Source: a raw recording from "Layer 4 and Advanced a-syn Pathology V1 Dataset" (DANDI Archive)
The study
Alpha-synuclein preformed fibrils, which seed Lewy-like aggregates, were injected into mouse primary visual cortex (V1). Neuronal calcium was then imaged in vivo to follow activity in layer 4 (3-6 months after injection) and, in another mouse line, at an advanced stage of pathology.

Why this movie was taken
It is one of many runs in the collection, not chosen for its content. Live Scnn1a-Cre:GCaMP8s mouse 1087, V1, 6 months after injection; whether it received fibrils or was a control is not stated. The run is labelled DG, read as drifting gratings; stimulus times are not stored. Two-photon GCaMP8s, mainly in layer 4 excitatory neurons, brightens when they fire and does not label aggregates. Left: fluorescence, fixed contrast. Right: same field, dF/F above each pixel's 30th percentile in this clip, 0% (black) to +94% (white); falls below baseline are not shown, fine speckle is noise and embossed edges are motion. Raw frames 568-1167 of 1500 at 10 Hz, 4 averaged per frame (0.4 s), 150 frames, 0-59.6 s; brief events are blurred. Rigidly aligned and smoothed; bleaching not corrected. Scale not recorded; orientation may be rotated or mirrored.

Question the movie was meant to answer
Which cells in this field change their calcium signal during the visual stimulation run, when, and how are those changes distributed in space and time?

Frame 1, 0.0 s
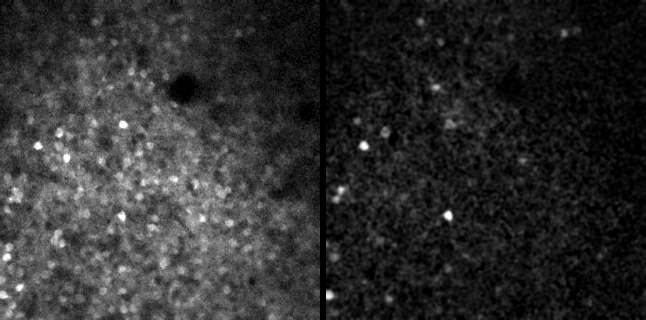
The field shows a sheet of excitatory neurons in visual cortex, mainly layer 4, the layer that receives much of V1's input from the visual thalamus and passes it on to other layers. When such a neuron fires, voltage-gated channels admit calcium, which binds GCaMP8s and brightens the soma; the signal then fades as calcium is pumped out and buffered. Small, closely packed somata sit in a hazy glow of dendrites and axons, and the round dark gap is probably a blood vessel cut across, since it holds no sensor. In other V1 work, drifting gratings drive neurons selectively by orientation and direction, with neighbouring mouse cells often preferring different stimuli. The run can test whether that sparse recruitment appears here, but without stimulus times or the animal's treatment it cannot reveal tuning or an effect of synuclein.

The population is now sparsely active. Three well-separated somata are far above their own baselines: a central one, one further toward the field's edge, and one cut by that edge. A close pair near the same edge is also raised, and a few others are weakly elevated, one as a ring that fits sensor kept out of the nucleus. Several somata with bright fluorescence show little dF/F, so brightness alone does not mark current firing. The clip begins mid-run, so these calcium rises may have started earlier.

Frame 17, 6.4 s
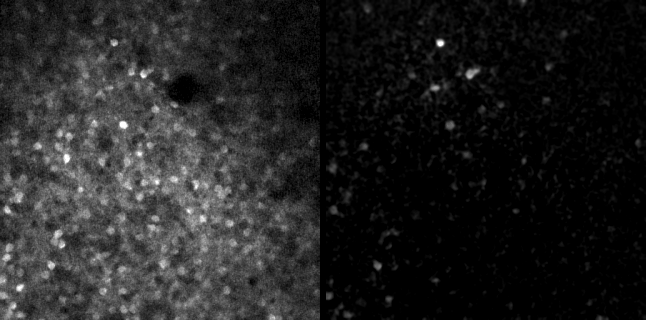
The active set of neurons largely turns over. The central soma that was strongly raised is near baseline by 1.2 s, while the other two strong cells, including the one cut by the field's edge, stay high through 4.4 s and then fade to a trace by 6.4 s. GCaMP8s is known to decay in well under a second to about a second after brief firing, so these long plateaus probably reflect repeated spikes, whereas the central cell simply stopped.

The ring-like cell jumps by 0.4 s, and several somata lower in the field and toward that edge climb over the first 1.6 s, joining the close pair that was already raised. Most fade by 4.4-5.2 s. By 6.0-6.4 s activity has moved to other cells: a soma that was quiet before is now strongly raised, and two touching somata beside the vessel brighten, one of which had also been raised from 1.6 to about 3 s. Turnover is not complete, since a soma nearby between vessel and edge stays moderately raised throughout.

These rises are scattered, with no spreading front. A change of grating could recruit a different subset like this, but spontaneous or arousal-linked firing fits too.

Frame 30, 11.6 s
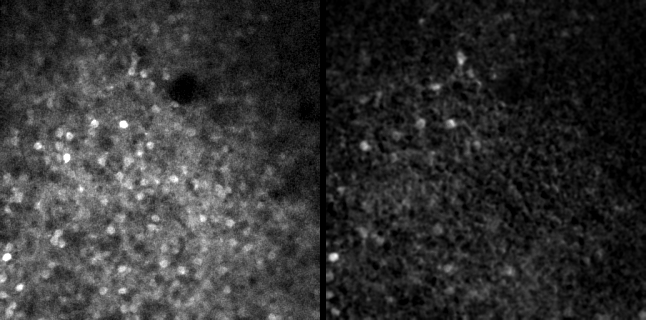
Firing passes to another scattered subset, with a lull between. The soma that was strongest at 6.4 s holds through 7.2 s, weakens at 8.0 s and is lost by 8.8 s. The touching pair beside the vessel fades sooner, but one member is strongly raised again from 9.6 s, so at least that cell is recruited repeatedly. By 10.4-10.8 s a cell at the field's edge has risen strongly, with weaker rises in several separate somata. The edge cell remains high at 11.6 s, probably through continued spiking.

At 8.8 s, and more strongly at 11.6 s, a diffuse rise spreads between the somata, which shared activity in dendrites and axons could produce. At 11.6 s the texture is also embossed, which fits a very small sideways shift, several somata change together and an elongated structure appears near the vessel. The resting pattern of quiet somata still matches the frames around it, so a large change of depth is unlikely, but cells bright only in that frame are not secure evidence of firing. Such movement could accompany locomotion or arousal, neither of which is recorded here.

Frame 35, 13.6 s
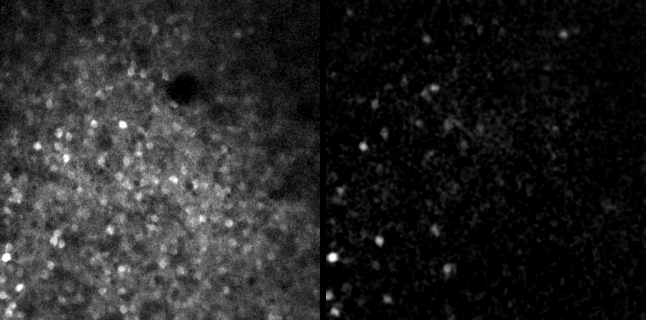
Firing now builds in several scattered neurons while the edge cell stays strongly raised throughout, extending its probable spike train to more than 3 s. One soma in the lower part of the field climbs from about 12.4 s and is still high at 13.6 s. A neighbour rises with it but is already fading by then, and another, weakly raised at 11.6 s, strengthens around 13.2 s. A distant soma beyond the vessel brightens over the last second. Partly overlapping but unequal time courses fit cells with different drive or preferences, though a shared stimulus cannot be shown.

The diffuse rise drops at 12.0 s, returns at 12.4-12.8 s and is nearly gone by 13.6 s, while several somata keep their signal; shared neuropil activity or further small tissue movement could explain it. Three somata raised at 11.6 s remain raised through 13.2 s, making real firing more likely for them. The elongated structure near the vessel fades over about a second rather than vanishing at once, so calcium decaying in a process is as plausible as movement.

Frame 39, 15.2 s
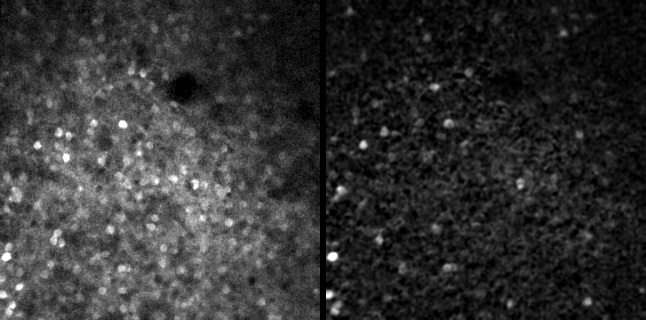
Firing now passes to a loose group of neighbouring somata on the side of the field away from the vessel. Several strengthen between 14.0 and 14.4 s and stand out at 14.8 s even though the diffuse signal is then low, so general haze does not explain them. By 15.2 s some have faded while at least two persist, which suggests different spike trains, although a small depth shift could contribute to the joint rise.

The edge cell stays strongly raised, now for about 5 s, while a soma near it peaks at 14.0-14.4 s and drops sharply by 14.8 s, probably because its spiking stopped. Another soma, near the middle of the field and well apart from that group, appears at 14.4 s and is still raised at 15.2 s. The distant soma beyond the vessel weakens.

The diffuse rise returns at 15.2 s with embossed texture, so somata first appearing then are not secure responses. Local drive could recruit neighbours this way, but no common stimulus is demonstrated.

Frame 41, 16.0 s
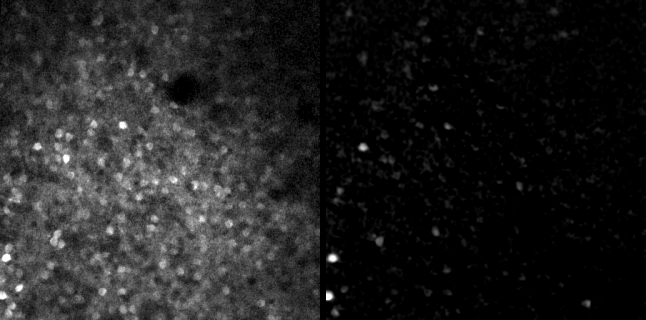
The population falls back toward quiet, leaving a few neurons strongly active. The diffuse signal that returned at 15.2 s is weaker at 15.6 s and almost gone by 16.0 s, and the haze between somata dims too. Shared firing ending in dendrites and axons would do this, and the speed suits GCaMP8s decay, but a slight tissue shift may contribute. Because falls below baseline are hidden, active suppression cannot be judged.

Three somata stay well raised as the haze drops: the edge cell, now high for about 6 s, another at the same edge, and one from the group away from the vessel. Their signals therefore probably reflect continued spiking rather than the general rise.

The mid-field soma and a touching pair lower down fade, and only one pair member remains clear at 15.6 s. A nearby soma changes little, so the decline is uneven between cells. A stimulus ending could cause this, but so could an arousal change.

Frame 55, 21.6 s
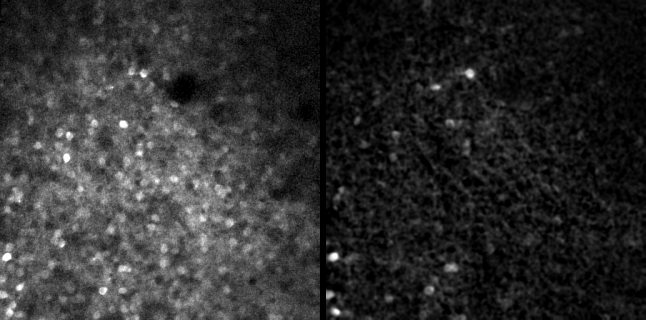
Scattered neurons keep taking turns, now through slower, overlapping episodes. As the raised soma from the group away from the vessel slowly fades, a neighbour brightens by 16.8 s, stays high through 18.8 s and is weak by 19.6 s. Across the field, another soma stands out at 18.0-18.8 s, then falls sharply by 19.6 s. At 18.0 s a thin process running from it is also raised, probably its own dendrite carrying calcium from backpropagating spikes or local synaptic input.

Between 19.6 and 20.4 s the population is quiet again, and even the edge cell dips to about half its earlier level. It nevertheless stays above baseline throughout, now for about 11 s, most simply through renewed spiking, although slow drift could add to it. Two other cells along the same edge, both nearer the corner, are also raised for most of this time, so prolonged activity is shared locally rather than unique to one cell.

A soma beside the vessel rises at 20.8 s and is strong by 21.2 s, and a flattened bright spot next to it rises with it. Both stand out at 21.2 s when the diffuse signal is low, which favours real firing. Somata first seen in the diffuse rise and embossing at 21.6 s are insecure.

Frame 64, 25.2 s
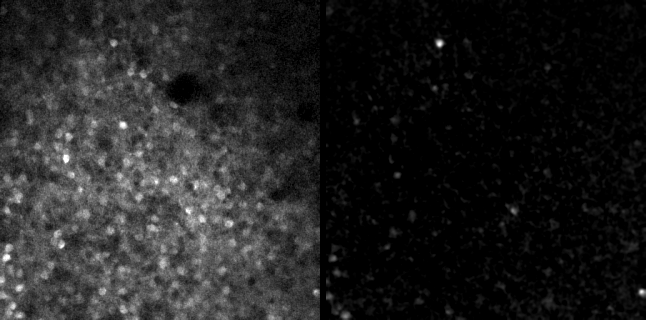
Firing passes from a fading set of neurons to a few new, widely separated ones. The soma beside the vessel weakens from 22.4 s and is lost by about 23.2-24.0 s. A central soma and the touching pair low in the field stay raised through 23.2-23.6 s, then fade. The long-active edge cell also declines to a faint trace by 25.2 s, so its probable spike train is ending after about 15 s.

At 24.4-24.8 s, two somata at distant parts of the field become strongly active, one of them cut by the far corner, and both hold at 25.2 s while the diffuse signal is low. A weaker mid-field soma does the same, so firing is more likely than haze or movement. Such near-simultaneous recruitment fits a shared stimulus for cells with similar preferences, but chance coincidence is possible.

The diffuse rise returns at 22.8-23.2 s and again at 24.4 s, making somata seen only then insecure. Two widely separated somata that appear at 23.2 s remain raised at 23.6 s when the haze has gone, so their brief firing is likely.

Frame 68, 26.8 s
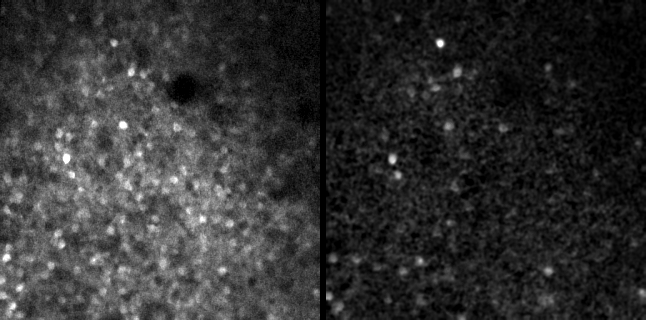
Firing spreads from a few isolated neurons to a larger scattered set, as two close neighbours join. Of the two distant somata that rose together before 25.2 s, the one toward the vessel end stays strongly raised throughout. The other, at the far corner, declines to about half its level but is still clearly active, whereas the mid-field soma is lost by 26.0 s. The distant two therefore stay active together, with the corner cell perhaps adapting more; this is compatible with a shared drive without proving one.

In the close pair, one member, already faintly raised at 25.2 s, reaches a plateau by 26.0 s, while its partner catches up and then climbs past it by 26.8 s. These offset time courses suggest separate spike trains. A soma between the persistent cell and the vessel also strengthens by 26.0 s. All three stand out when the diffuse signal is low, so firing is likely.

The diffuse rise is embossed at 25.6 s, fitting movement, then returns at 26.4-26.8 s with little embossing, which favours shared neuropil activity. Several weaker somata lower in the field emerge with it and are less secure.

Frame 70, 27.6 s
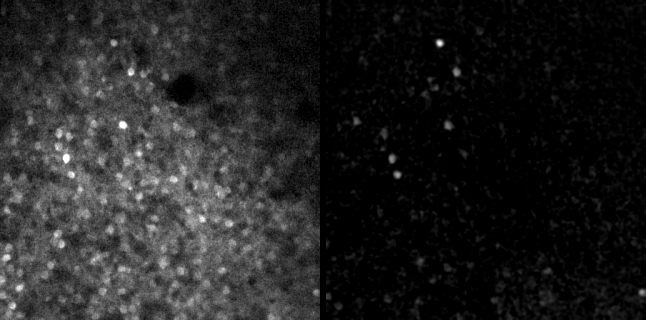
The population falls back toward quiet, leaving a handful of neurons firing. The diffuse signal drops steeply over 0.8 s, and the glow between somata dims with it. That speed suits GCaMP8s decay after shared activity in dendrites and axons ends, though a small depth shift remains possible.

The strongly active cell toward the vessel end, its distant counterpart at the far corner, the soma between the first and the vessel, a soma nearer mid-field and the close pair all stay raised as the haze goes, so their calcium is not just the general rise and probably reflects continued spiking. Within the pair, the stronger member at 26.8 s weakens while its neighbour holds, and by 27.6 s they nearly match, further evidence of separate spike trains.

The less secure somata lower in the field mostly fade with the haze. One is still clear at 27.2 s before nearly vanishing, which favours a brief real response. Two faint rises near the pair at 27.6 s are too weak to call.

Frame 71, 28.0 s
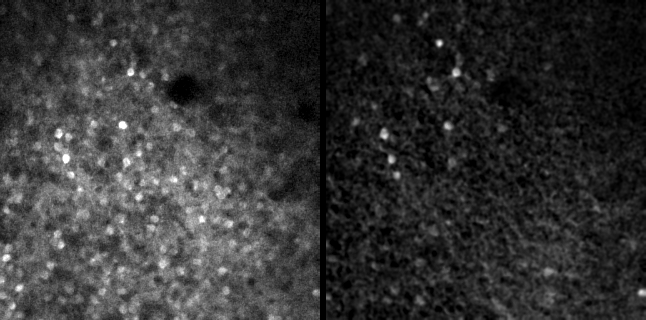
The population switches back from its brief quiet: calcium rises diffusely across most of the field within 0.4 s. Shared input and spiking could load dendrites and axons this fast. The dF/F texture is grainy and faintly streaked, as a very small sideways shift would give, but quiet somata keep almost the same pattern as before, so movement alone is unlikely to explain the rise.

One neuron near the close pair rises well beyond this general increase. It was one of the two rises too faint to call at 27.6 s, and its jump while already above baseline favours real spiking; the other faint one barely changes. The close pair stays raised, now with its first member slightly ahead, and the soma between the persistent cell and the vessel strengthens. The persistent cell weakens slightly but stays high, probably still firing.

A soma low in the field, faint before the haze returned, also brightens modestly. The weak mid-field soma that appears only now is less secure.

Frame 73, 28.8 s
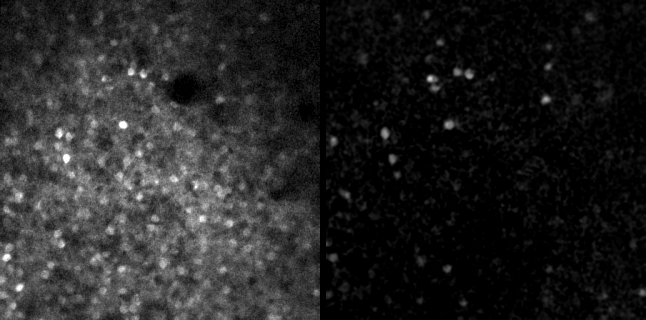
Firing passes to a new set of neurons around the vessel as the diffuse calcium rise subsides in two steps. By 28.4 s, two touching somata, a neighbour of the already active soma between the persistent cell and the vessel, and a distant soma beyond the vessel have all risen. The latter two strengthen further by 28.8 s, when that neighbour matches the soma beside it. Because these rises grow or hold while the haze falls, real spiking is likely, and a shared input could drive them together. A small depth shift may add to the first step.

The persistent cell drops steeply to a weak trace, so its spiking has at least paused after about 4 s of strong activity. The close pair fades, one member almost completely, while the neuron near it that jumped at 28.0 s and the soma nearer mid-field stay raised, probably still firing.

The low-field soma fades with the haze, and the doubtful mid-field one is lost by 28.4 s, which fits shared haze or movement. Faint somata at the edge, seen only at 28.8 s, remain uncertain.

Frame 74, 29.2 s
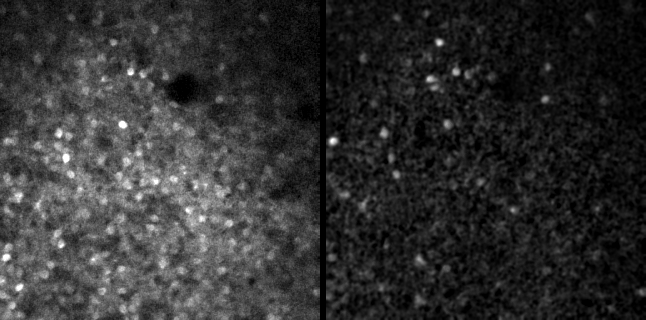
The population turns over again as diffuse calcium returns within 0.4 s. Three neurons rise well beyond it, each already weakly raised at 28.8 s: an edge soma, the persistent cell toward the vessel end, and the second member of the close pair. Renewed or strengthening spiking is likely in all three, so the persistent cell's drop was a short pause and not the end of its activity. The edge soma's jump also makes its earlier faint rise, called uncertain, more credible, whereas another faint edge soma fades.

Other neurons fall despite the rising haze. The first member of the close pair dims as its partner recovers. Of the two neighbours beside the vessel that matched at 28.8 s, one holds and the other drops sharply; the distant soma beyond the vessel also fades. Opposite changes in close neighbours fit separate spike trains rather than one shared signal, and could reflect different stimulus preferences.

The haze is grainy, so slight movement may contribute, although quiet somata keep their pattern. Several weak somata lower in the field, one with a process-like extension, appear only with it and remain insecure.

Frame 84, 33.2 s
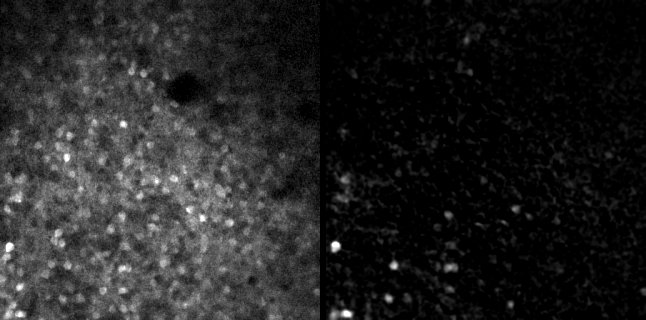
Firing moves from neurons around the vessel to a different set on the far side of the field. At 30.0-30.4 s, the neurons near the vessel brighten with a branching process, while a patch of diffuse calcium rises away from them, probably in local dendrites and axons. Embossing at 30.4 s adds movement, but the process is still raised at 31.2 s when haze is low, favouring calcium in a dendrite. The patch has mostly faded by then.

The edge soma is weak by 31.2 s and lost by 32.4 s. The soma nearer mid-field fades more slowly, ending an episode of more than 4 s. Lower in the field, one soma peaks at 30.8 s and is weakening when a neighbour jumps at 32.0 s, holds at 32.4 s, then drops: sequential firing, perhaps from different drive. That neighbour is the central cell that was strongly active at the start and had been quiet since about 4 s, so one neuron is recruited again after a long silence.

By 33.2 s several low-field somata and another edge cell stand out against almost no haze, so their firing is likely. One near the corner was also raised at 31.2 s, indicating repeated recruitment. A new grating could produce this turnover, but stimulus timing is unknown.

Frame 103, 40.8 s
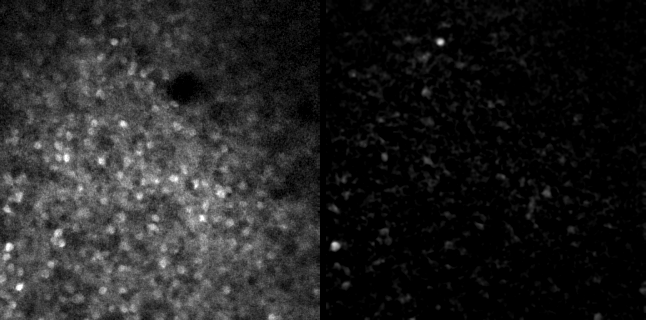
Firing first widens among the low-field neurons, then moves to a mid-field set and out to separate cells before the population quiets. At 34.4-35.2 s two more low-field somata reach strong peaks, giving one of the broader active sets of the run. The low-field and corner somata secure at 33.2 s then drop out unevenly: one is weak by 35.6 s, while one member of a touching pair outlasts its partner and fades after that. By 36.8 s two mid-field somata jump from near baseline although the diffuse signal is low, so spiking is likely. One is weak by 38.4 s; the other declines more slowly, a difference their spike trains could produce.

By 38.4 s the cell toward the vessel end that persisted earlier is strongly raised again, as is a distant soma on the far side of the field. The distant cell soon fades, but the first still stands out at 40.8 s. The edge cell, strong since about 33 s, dips at 36.8-37.2 s, recovers by 37.6 s and is fading at 40.8 s. This suggests two bouts of spiking, although the tissue was also displaced during the dip. This succession could follow changing gratings, but ongoing spontaneous activity fits equally well.

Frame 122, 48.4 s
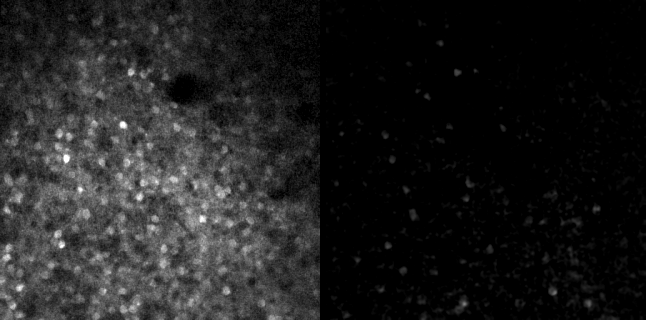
Firing passes through another scattered set of neurons, then nearly the whole population falls quiet. The edge cell is weak by 42.0 s, while the soma toward the vessel end stays strong through 43.6 s, weakens, partly recovers at 45.6 s and is nearly gone only by 48.4 s. A low-field soma, faint at 42.0 s, jumps by 42.4 s and declines over several seconds. That is slower than GCaMP8s decay alone, so spiking probably tapers rather than stops. The far-corner cell that had paired with the vessel-end soma earlier peaks with it but is faint by 44.8 s.

Two neighbouring somata then rise on the side away from the vessel, as the far corner stays dark. A soma near the vessel fluctuates at a modest level, then jumps to its peak at 46.4 s and declines over the next 2 s, so its main recruitment is abrupt.

Diffuse calcium is widespread at 46.0-47.2 s and almost gone at 48.4 s, when many somata keep only weak traces. Shared drive or arousal ending could silence them together, though a depth shift may deepen the fall. A low-field soma that climbs at 46.8 s, before the haze strengthens again, and peaks at 47.2 s probably fired briefly.

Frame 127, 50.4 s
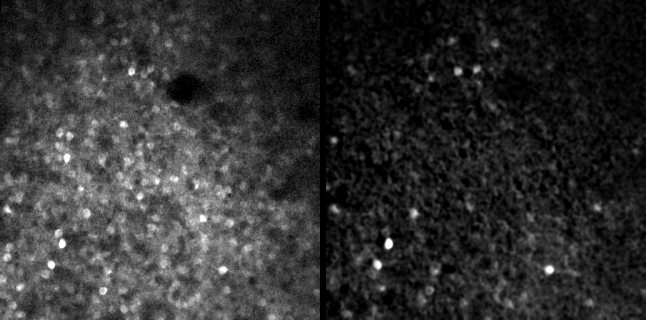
The population reaches its quietest point at 48.8 s, then a few neurons low in the field start firing in sequence. The soma that leads, on the side away from the vessel, is the same one that jumped at 42.4 s: modestly raised at 49.2 s, it is very strong by 49.6 s and holds through 50.4 s, longer than one brief burst would be expected to last, so spiking probably continues. A neighbour is only weakly raised at 49.6-50.0 s and jumps by 50.4 s, while a soma well across the low field climbs steadily from 49.2 s. A shared drive with different latencies could stagger them, but so could independent inputs.

All three stay raised at 50.0 s, when the diffuse signal dips, so haze does not explain them. Two somata near the vessel also persist, more weakly, whereas one near the low corner peaks at 49.6 s and fades.

Diffuse calcium returns at 49.2 s and again at 50.4 s. At 50.4 s its embossed grain goes with a measurable displacement of the tissue, so movement contributes then, although shared input after the lull is possible.

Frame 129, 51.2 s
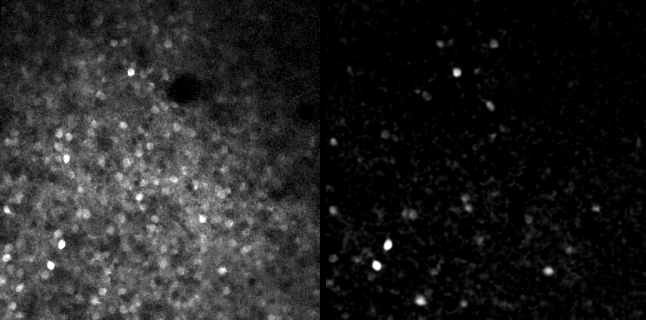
The population drops back toward quiet while a few neurons keep firing. Diffuse calcium persists at 50.8 s, then nearly vanishes by 51.2 s as the glow between somata dims, which fits shared dendritic and axonal activity ending, perhaps with a small depth shift.

The low-field leader stays very strong, now for about 1.6 s, and its neighbour climbs to match it, so both probably continue spiking. The soma across the low field weakens instead, ending its climb. Another soma, near the bottom edge, appears at 50.8 s and strengthens as the haze goes, making it a likely new recruit.

Beside the vessel, two neighbours that were similarly raised at 50.4 s part ways: one strengthens and the other fades almost completely, suggesting separate spike trains. An elongated spot nearby appears at 50.8 s and outlasts the haze, favouring real calcium in a soma or process, although movement may affect its shape. Two touching mid-field somata also persist weakly. A common drive could recruit some of these cells, but their differing time courses do not require one.

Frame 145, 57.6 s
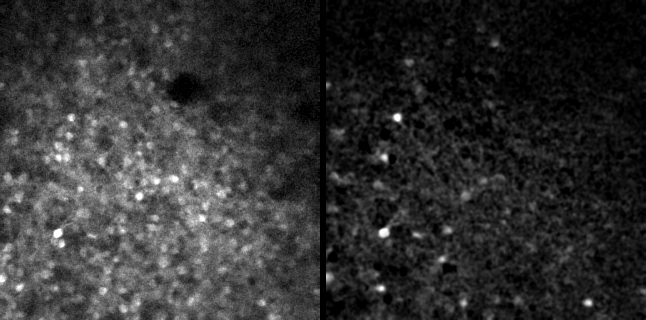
Activity leaves the low-field pair and passes through neurons near the vessel, then back to the side of the field away from it. The pair stays very strong through 52.4 s, then its members part: the leader holds at a lower level until 54.0 s, while its neighbour drops steeply by 52.8-53.2 s and recovers briefly at 54.0 s. Both have faded by 55 s, so each probably tapers with its own spike train. Beside the vessel, a close neighbour of the active soma jumps at 52.0 s and holds through 54.4 s, outlasting the haze, as the first soma fades over about a second. A cluster on the side away from the vessel brightens at 54.0-54.4 s and fades unevenly. The field falls almost as quiet at 54.8 s as at 48.8 s.

At 55.6 s the diffuse signal rises while few somata stand out, so haze need not track strong somatic firing. Three somata already raised at 56.4 s, when haze is low, stay raised or strengthen by 57.6 s, favouring real spiking. Next to the former pair, another soma jumps by 57.6 s with a thin process, probably its dendrite carrying calcium. Dark gaps beside several cells mark somata that have dimmed below baseline over many seconds, through lower activity or slow depth drift; they are not a sign of sudden movement.

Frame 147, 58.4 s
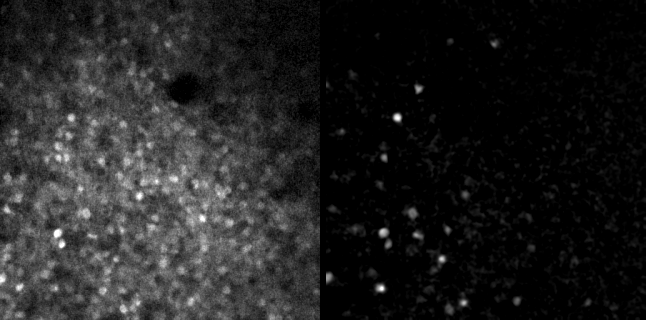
The population falls back toward quiet in two steps, while a few scattered neurons continue firing. Diffuse calcium drops by 58.0 s and is nearly gone at 58.4 s, as expected if shared dendritic and axonal activity ends.

The soma with the process dims only slightly, but the process fades first, becoming faint by 58.0 s and undetectable at 58.4 s. Faster dendritic calcium clearance could do this, but so could the dendrite leaving focus. The soma touching it, the former leader of the low-field pair, fires again: it jumps at 58.0 s and dims only modestly. Near the far end of the former process, another soma strengthens as the haze falls, making its firing likely; this does not show a connection between them.

About midway between the vessel and the near edge of the field, a soma jumps at 58.0 s and is still well raised at 58.4 s. The distant low-corner soma drops sharply, whereas two somata on the side away from the vessel stay strongly raised, probably still spiking.

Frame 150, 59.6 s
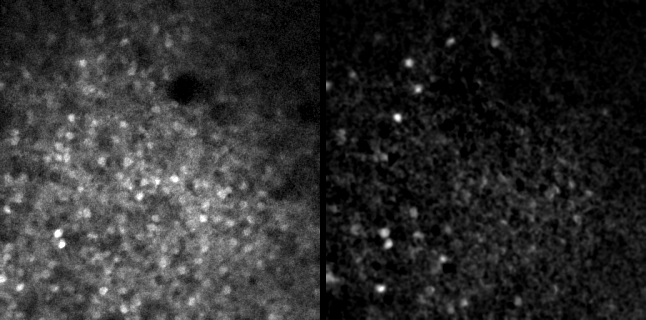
Firing gains a new recruit on the side of the vessel facing the persistent cells, while several low-field neurons fade. The recruit, near baseline at 58.4 s, rises at 58.8 s and is strong by 59.2 s although the diffuse signal has dropped, so spiking is likely. It stays high at 59.6 s with a neighbour already active, which could share its drive.

Two other somata on the side away from the vessel stay strongly raised, probably still firing. Between them, one member of a touching pair dips at 59.2 s as its partner, the former low-field leader, holds, again suggesting separate spike trains. A mid-to-low-field soma peaks at 58.8 s and fades.

Diffuse calcium returns at 58.8 s and 59.6 s with coarse grain; tissue position is measurably off at 59.6 s, so movement may contribute then. A few mid-field somata persist weakly through the dip at 59.2 s.

The clip ends with sparse, shifting recruitment and no travelling front; without stimulus times, visual and spontaneous firing cannot be separated.

